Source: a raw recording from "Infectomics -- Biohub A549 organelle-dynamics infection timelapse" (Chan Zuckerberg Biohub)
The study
The archive films live human lung adenocarcinoma A549 cells carrying fluorescent reporters, with and without flavivirus infection, by correlative label-free and light-sheet microscopy. With this marker there are 9 uninfected fields (well A2) and 45 fields of dengue virus at MOI 5 (five other wells).

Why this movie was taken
It is one uninfected control field, given neither virus nor vehicle, for comparison with the infected wells; it was not chosen for any event and may be uneventful. Left: light-sheet fluorescence, green = SEC61B (endoplasmic reticulum), magenta = pAL40 (viral infection reporter). From general knowledge, not the record, such sensors are anchored in the endoplasmic reticulum and enter the nucleus when the viral protease cuts them. Right: label-free phase of the same field, one plane. There are 67 frames, 30 min apart, from 3 h to 36 h after the other wells were infected, taking the archive's 'hours post perturbation' as the first frame; 0.227 µm per pixel. Fluorescence is a projection that may not span the cells' whole depth, reduced in size, at gamma 0.7 with fixed contrast; the brightest parts can saturate. Bleaching, drift and focus are uncorrected. Fields of one well may overlap, so they are not independent replicates.

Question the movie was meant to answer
Without virus, how do cell number and shape, the endoplasmic reticulum marker and the reporter's brightness and location behave over this period?

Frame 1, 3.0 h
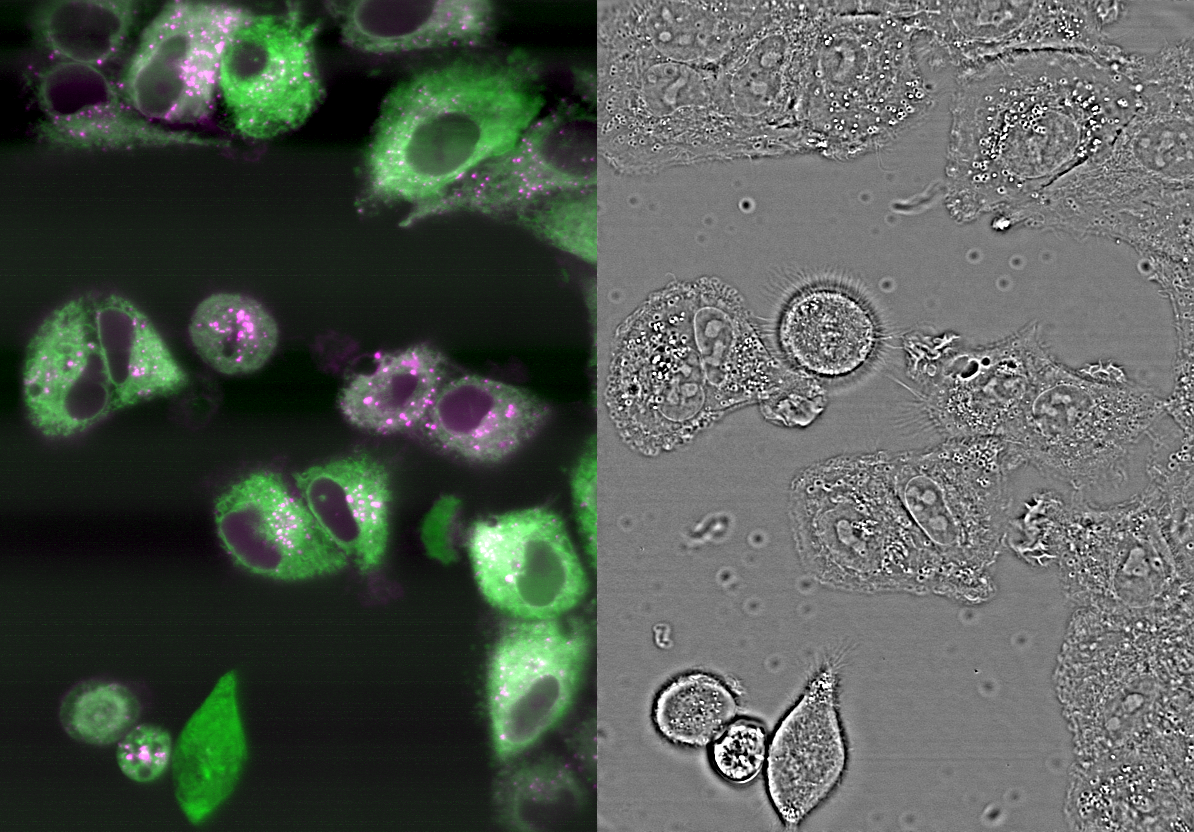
These are A549 lung adenocarcinoma cells, an epithelial line that spreads, crawls and divides on the substrate. SEC61B belongs to the translocon that passes new proteins into the endoplasmic reticulum, so its signal maps that network. Dengue virus translates and replicates on ER membranes, and a sensor like pAL40 is probably held there until the viral protease frees it to enter the nucleus. With no virus here, the field shows how growth, ER and reporter behave on their own.

Most cells are spread and in contact, as islands or as pairs that may be recent sisters, with open substrate left to grow into. The ER fills the cytoplasm and traces the nuclear envelope around SEC61B-poor nuclei, and its level varies widely between neighbours, as expected of unequal transgene expression. The reporter is concentrated in puncta, often clustered beside the nucleus, probably lysosomes or other vesicles collecting the protein. Several nuclei also carry a faint diffuse reporter signal, so weak nuclear signal alone cannot indicate infection.

A few cells are rounded, one with radiating retraction fibres; without visible chromosomes, mitosis and poor attachment are both possible. The small, coarsely granular round cell is more likely dying, while the refractile spindle-shaped cell is thicker and less spread than its neighbours.

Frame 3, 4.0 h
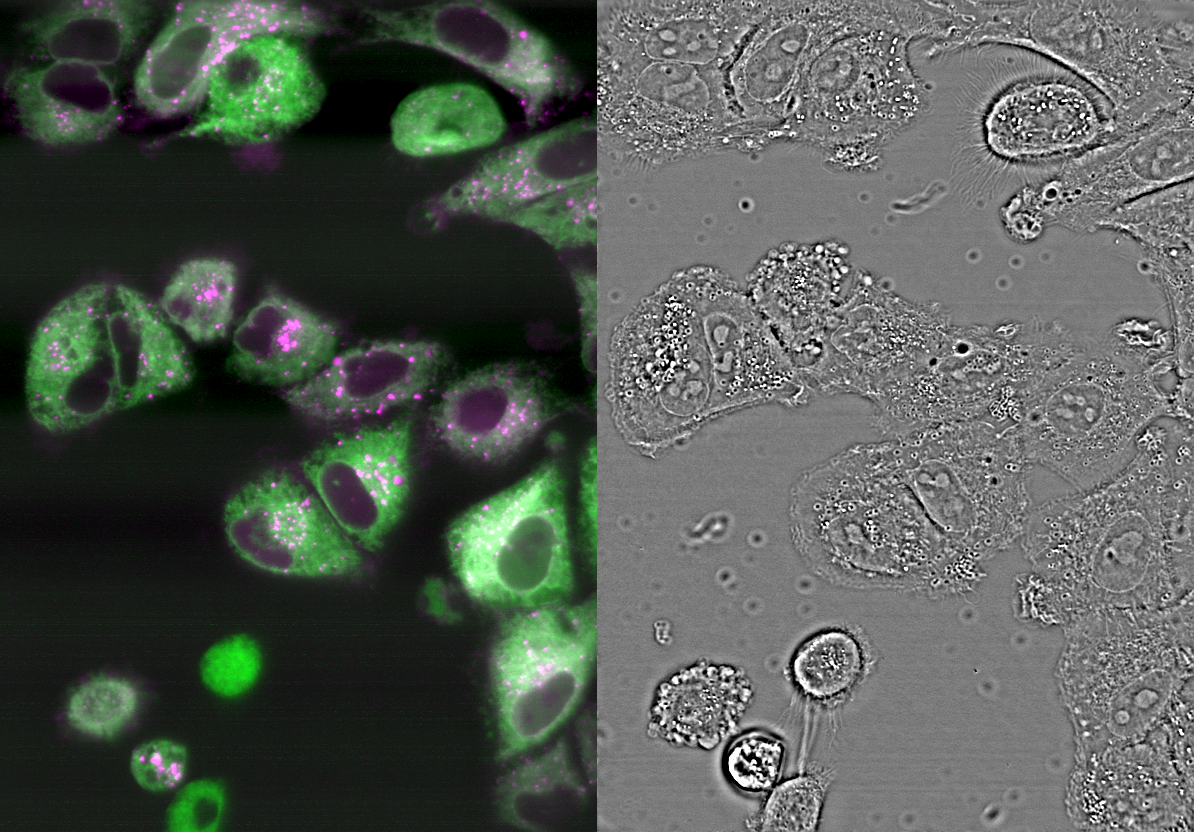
The culture is dividing. The round cell with retraction fibres has become two cells by 3.5 h, so it was in mitosis. Both daughters have inherited reporter puncta, now clustered beside their re-formed nuclei, and the ER again outlines those nuclei. One daughter is flat by 4.0 h, while its sister still blebs, probably as its cortex relaxes and it re-adheres.

The spindle-shaped cell I called merely less spread has also become two nucleated cells, so it was most likely dividing too. By 4.0 h one of them has rounded up, still tethered to the other by thin fibres.

Near the upper island, a well-spread, SEC61B-bright cell rounds up between 3.5 and 4.0 h, leaving retraction fibres. SEC61B now fills most of the space where its nucleus was excluded, suggesting envelope breakdown at mitotic entry. The other large round cell now blebs, which could mean spreading or early death; the small granular one stays round.

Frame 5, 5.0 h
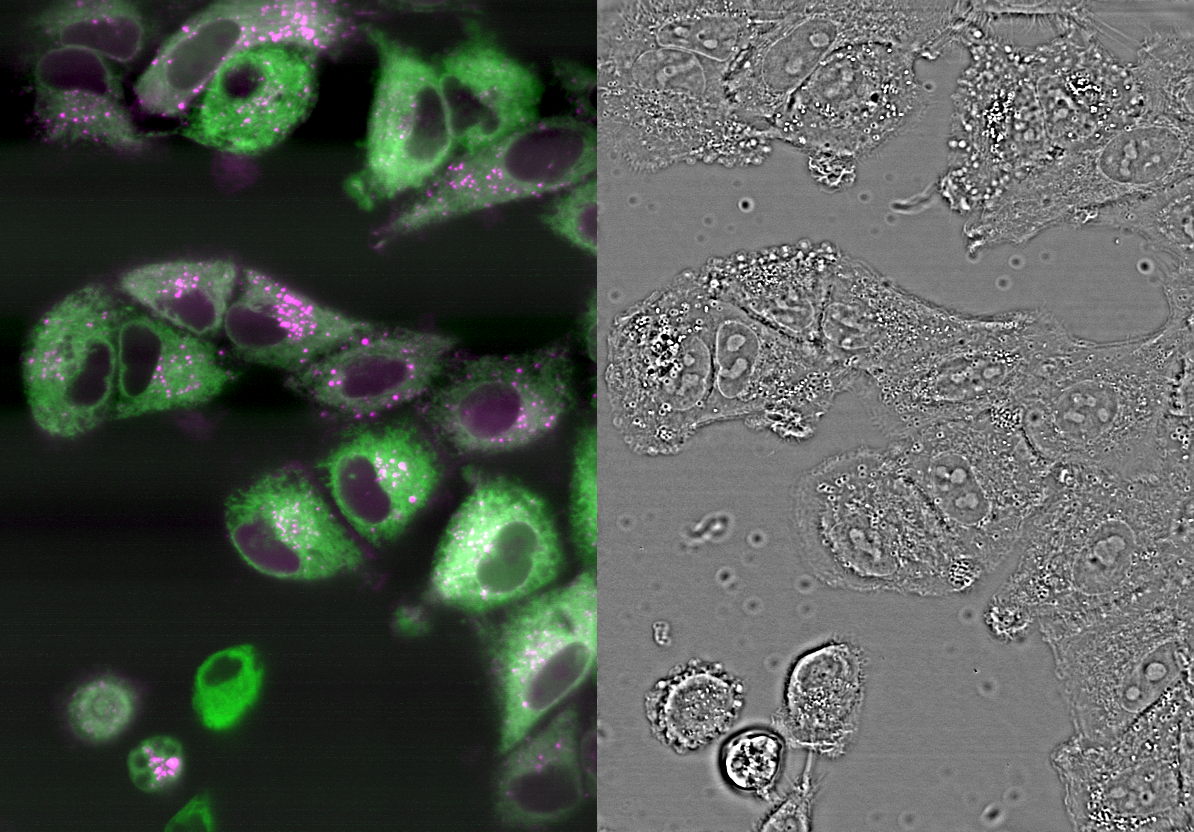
The SEC61B-bright cell that rounded up earlier was indeed in mitosis. By 4.5 h it is two blebbing daughters, each with a re-formed nucleus, so it went from spread cell to divided pair in about an hour or less. By 5.0 h both have flattened against each other, their nuclei are larger, and the ER outlines them again. That fits ER membrane rebuilding the envelope, followed by import and chromatin decondensation swelling the nuclei, while the relaxing cortex lets the daughters re-adhere.

The earlier sisters are further along. The one still blebbing at 4.0 h is now spread, and nuclei that looked lobed at 4.5 h have smoothed into single ovals. Their reporter puncta remain beside the nucleus, with no marked nuclear shift of the reporter.

The tethered round cell is spreading and its nucleus is visible again, so its rounding was probably late post-mitotic re-adhesion rather than death. The large blebbing cell and the small granular one have not spread, which makes poor viability more likely.

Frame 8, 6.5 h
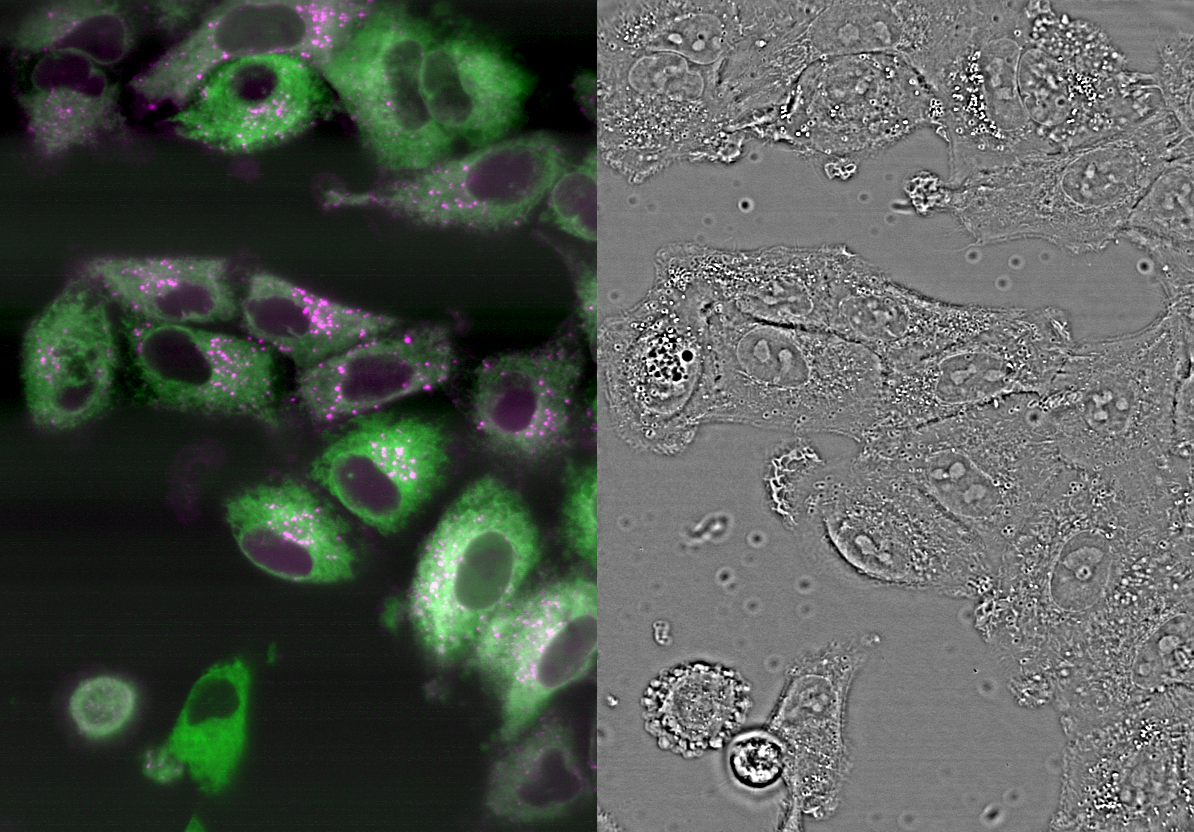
The culture is mainly spreading after division, with no new division visible. The recent SEC61B-bright daughters keep flattening and reach the island beside them, closing the gap. Their ER dims by roughly a seventh between 5.0 and 6.5 h as they widen, which thinner cytoplasm could explain, but other islands dim over the same time, so bleaching or focus may contribute. Their nuclei have rounded out into fuller, smoother ovals. The tethered cell has spread into an elongated shape, confirming its recovery.

At the free end of the middle island, one cell narrows while round bodies gather and enlarge beside its nucleus. SEC61B is absent from matching holes and the nucleus looks crowded aside, suggesting swelling or fusing vacuoles, although lipid droplets are possible.

The large round cell stops blebbing at 5.5–6.0 h, then resumes by 6.5 h. This suggests an active actomyosin cortex, so I judged its viability too pessimistically. The small granular cell's reporter and SEC61B fade abruptly by 6.0 h, through leakage or movement out of the imaged depth. Elsewhere the reporter remains punctate, without a marked nuclear shift.

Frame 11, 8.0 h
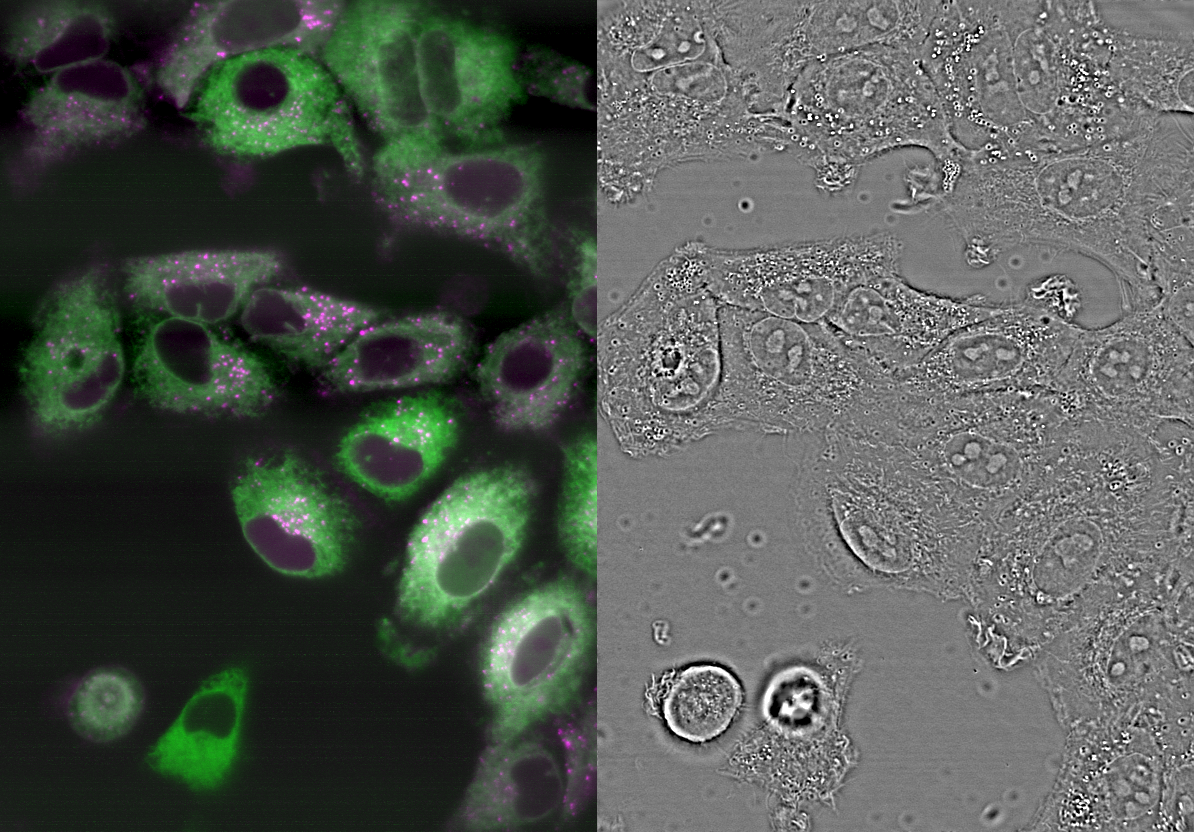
The cells mainly remodel their edges, with no new division visible. Below the upper island, one cell draws in its long tail after 7.0 h and broadens, as a migrating cell does when its rear adhesions release. Elsewhere folded ruffles rise at free edges. One on a middle-island cell is gone by 7.0 h, leaving a flat lamella, while a SEC61B-containing lobe appears at the lower island's edge by 8.0 h, so ER can reach such protrusions.

The vacuolated cell is recovering. Its vacuoles change between frames, and by 8.0 h few remain beside a clearly visible nucleus. They may be macropinosomes that fused and then shrank, making irreversible damage less likely.

The small refractile cell comes to lie over the formerly tethered cell, its remaining fluorescence lost by 7.0 h; engulfment is not shown. The large round cell loses most blebs by 8.0 h but does not spread. Elsewhere the reporter stays mainly punctate, often beside indented nuclei, with no marked nuclear shift.

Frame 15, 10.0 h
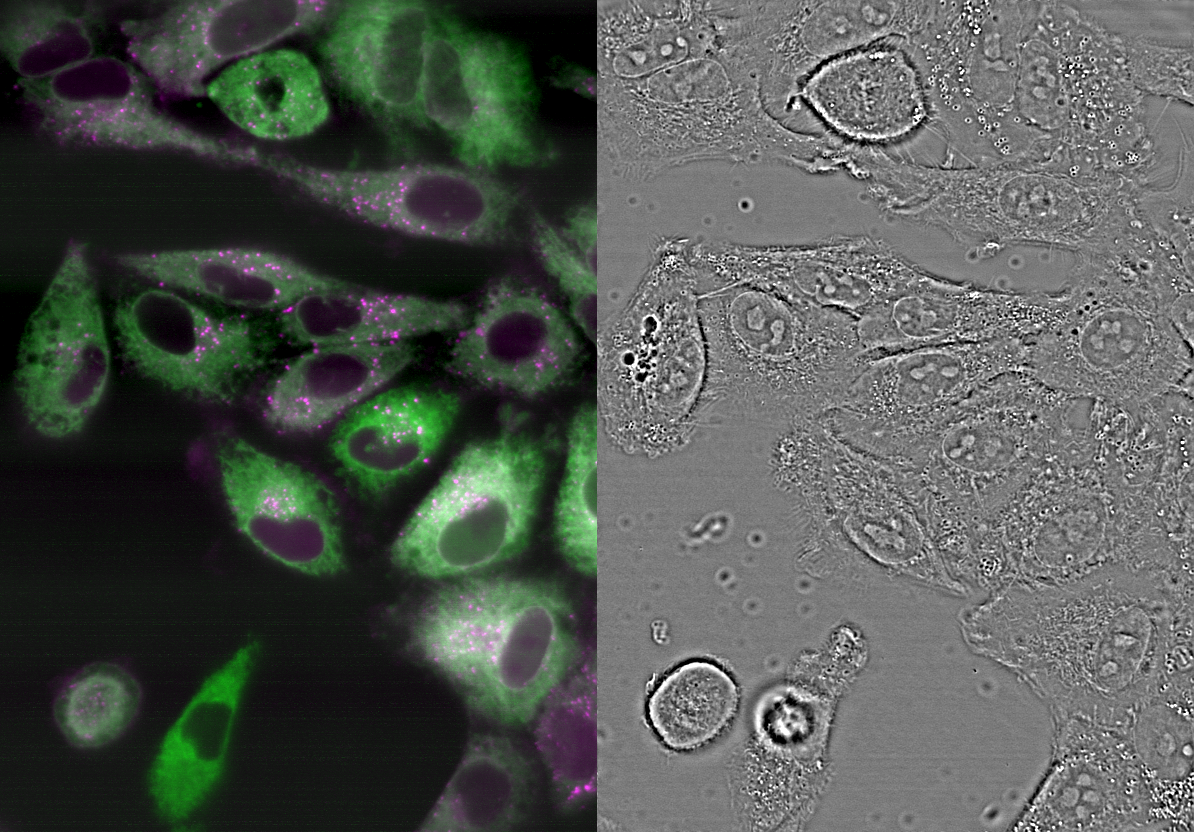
Another cell enters mitosis. The SEC61B-bright cell of the upper island is flat with an intact oval nucleus at 9.5 h. By 10.0 h it is rounded and trailing retraction fibres, with no nucleoli visible. ER now crowds around a small, irregular central gap, so its envelope has probably broken down, with condensed chromosomes excluding the ER. Separation is not yet visible. Below it, two neighbours extend long processes that meet along the island's edge.

I called the vacuolated cell recovering too soon: its vacuoles largely clear by 9.0 h, then a larger group is back by 9.5 h and persists as the cell narrows. Repeated macropinocytosis and fusion fit, but continuing stress is possible.

The large round cell blebs vigorously at 8.5–9.0 h, then smooths again, consistent with cycles of cortical contractility without spreading. Lower down, a cell advances a broad, ER-filled lamella into open substrate. One nucleus becomes more deeply indented beside its reporter puncta, but the reporter shows no marked nuclear shift.

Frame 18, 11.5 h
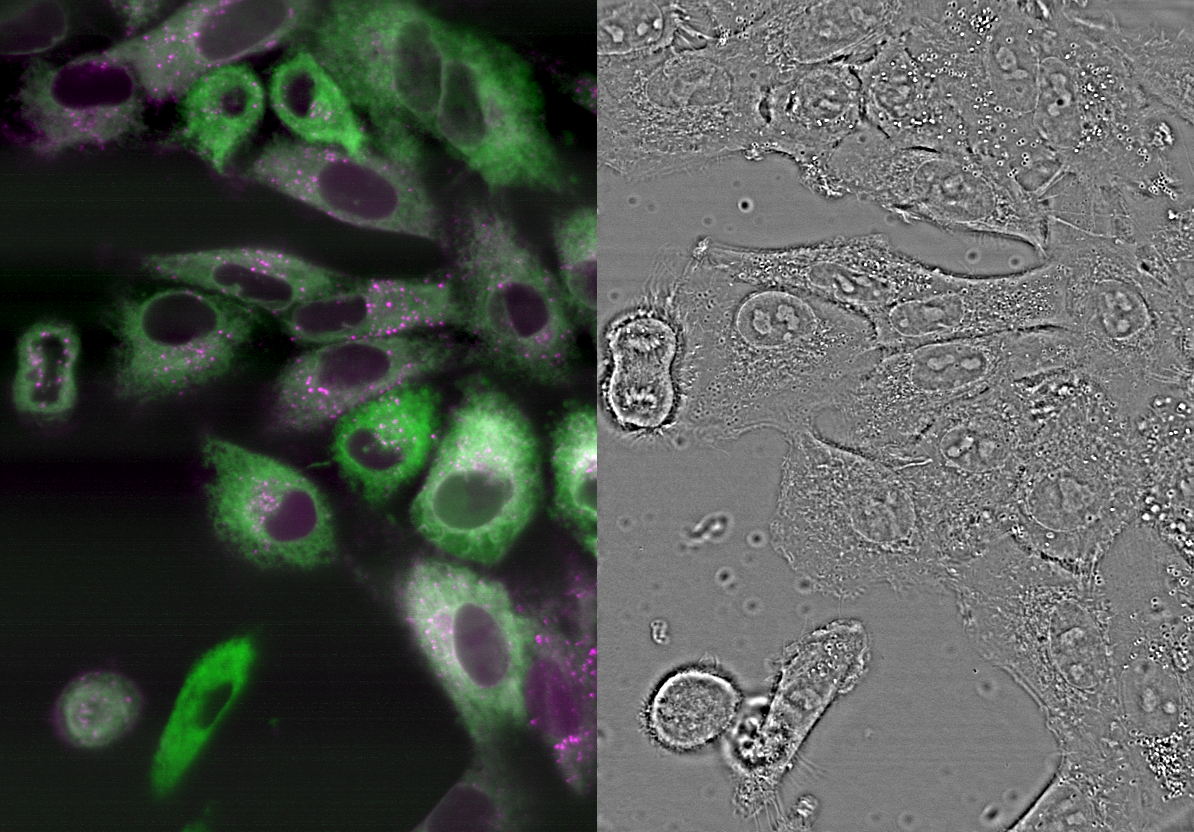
Two divisions show the culture still proliferating. The upper SEC61B-bright cell has two round daughters by 10.5 h, confirming mitosis. By 11.0 h their ER surrounds small re-formed nuclei, and by 11.5 h they are flattening, the same sequence as in the earlier pairs. A third SEC61B-bright cell, at the right edge, rounds at 10.5 h, blebs at 11.0 h and is flat by 11.5 h; it probably divides partly out of view.

The vacuolated cell loses its large vacuoles by 11.0 h while its nucleus is still visible. By 11.5 h it is rounded and pinched at the waist, so it passed from nuclear envelope breakdown to cytokinesis in about half an hour. SEC61B lines its cortex around a dumbbell-shaped gap, and the label-free image shows a granular chromosome mass toward each pole within it, so separated chromosomes and probably the spindle midzone exclude ER. The stress I considered was therefore not disabling, and its late narrowing was probably mitotic preparation.

Below the new daughters, a cell withdraws its long process and becomes compact, undoing the contact along the island's edge. The small refractile cell slips off its neighbour, arguing against engulfment, and the large round cell blebs again at 11.0 h. The reporter still shows no marked nuclear shift.

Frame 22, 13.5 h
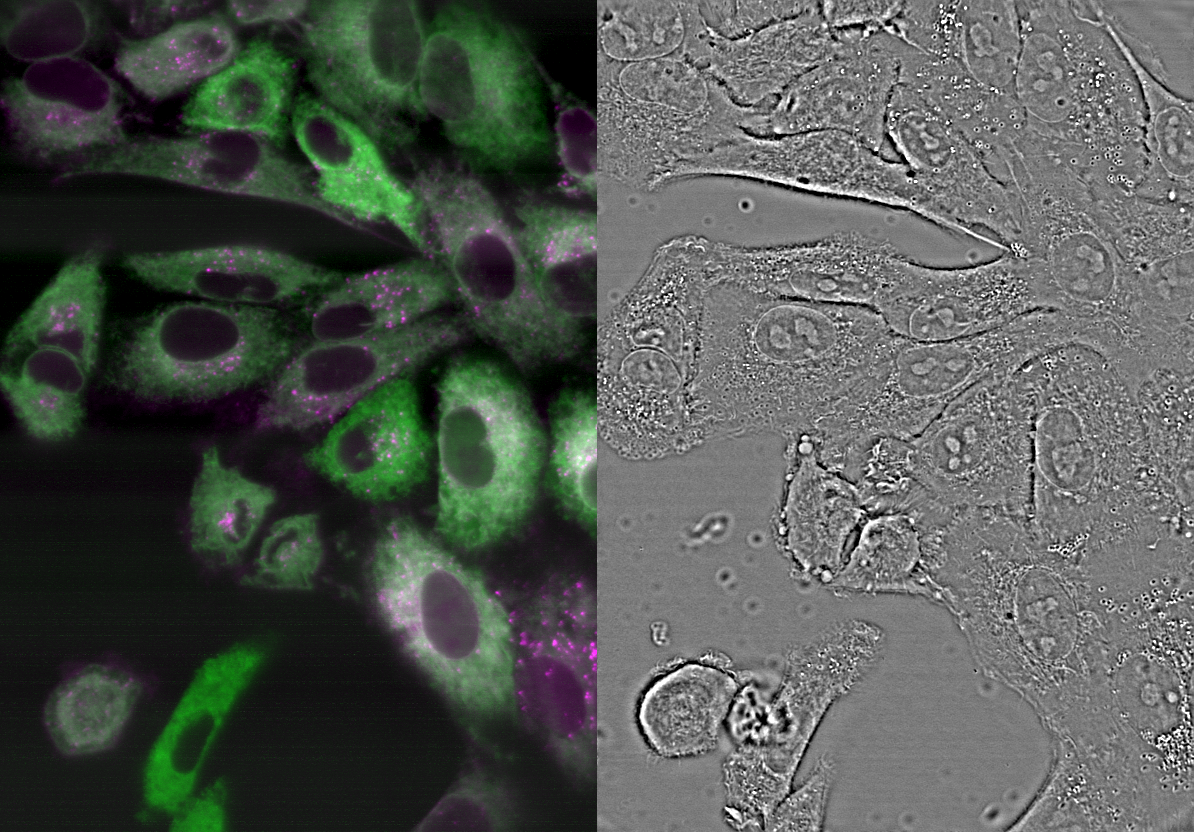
Two cells divide. A spread cell bordering the open substrate below the middle island has an intact nucleus at 12.5 h, but by 13.0 h SEC61B spreads across the former nuclear area and nucleoli are gone, suggesting envelope breakdown. By 13.5 h it is two small cells, each with ER around an irregular gap, probably chromatin. At 13.0 h it was still angular and attached, so any full rounding fell between frames.

At the upper edge of the field, a large cell with reporter puncta also has an intact nucleus at 12.5 h. By 13.0 h it has contracted, drawing away from its neighbours, with a ragged gap in its ER. By 13.5 h a smaller cell with a small re-formed nucleus lies there, its sister mostly out of view, so breakdown to re-formed nucleus took an hour or less.

The pinched cell has two daughters with re-formed nuclei by 12.0 h, confirming cytokinesis, and they then spread against the island. In the upper pair, one daughter elongates across its neighbour, whose nucleus becomes indented as that cell stretches along the free edge, perhaps through crowding.

The SEC61B-bright large cell narrows while its oval nucleus becomes kidney-shaped, without losing its envelope. The large round cell becomes more angular by 13.5 h, possibly starting to spread. The reporter stays mainly punctate, with no sustained nuclear shift.

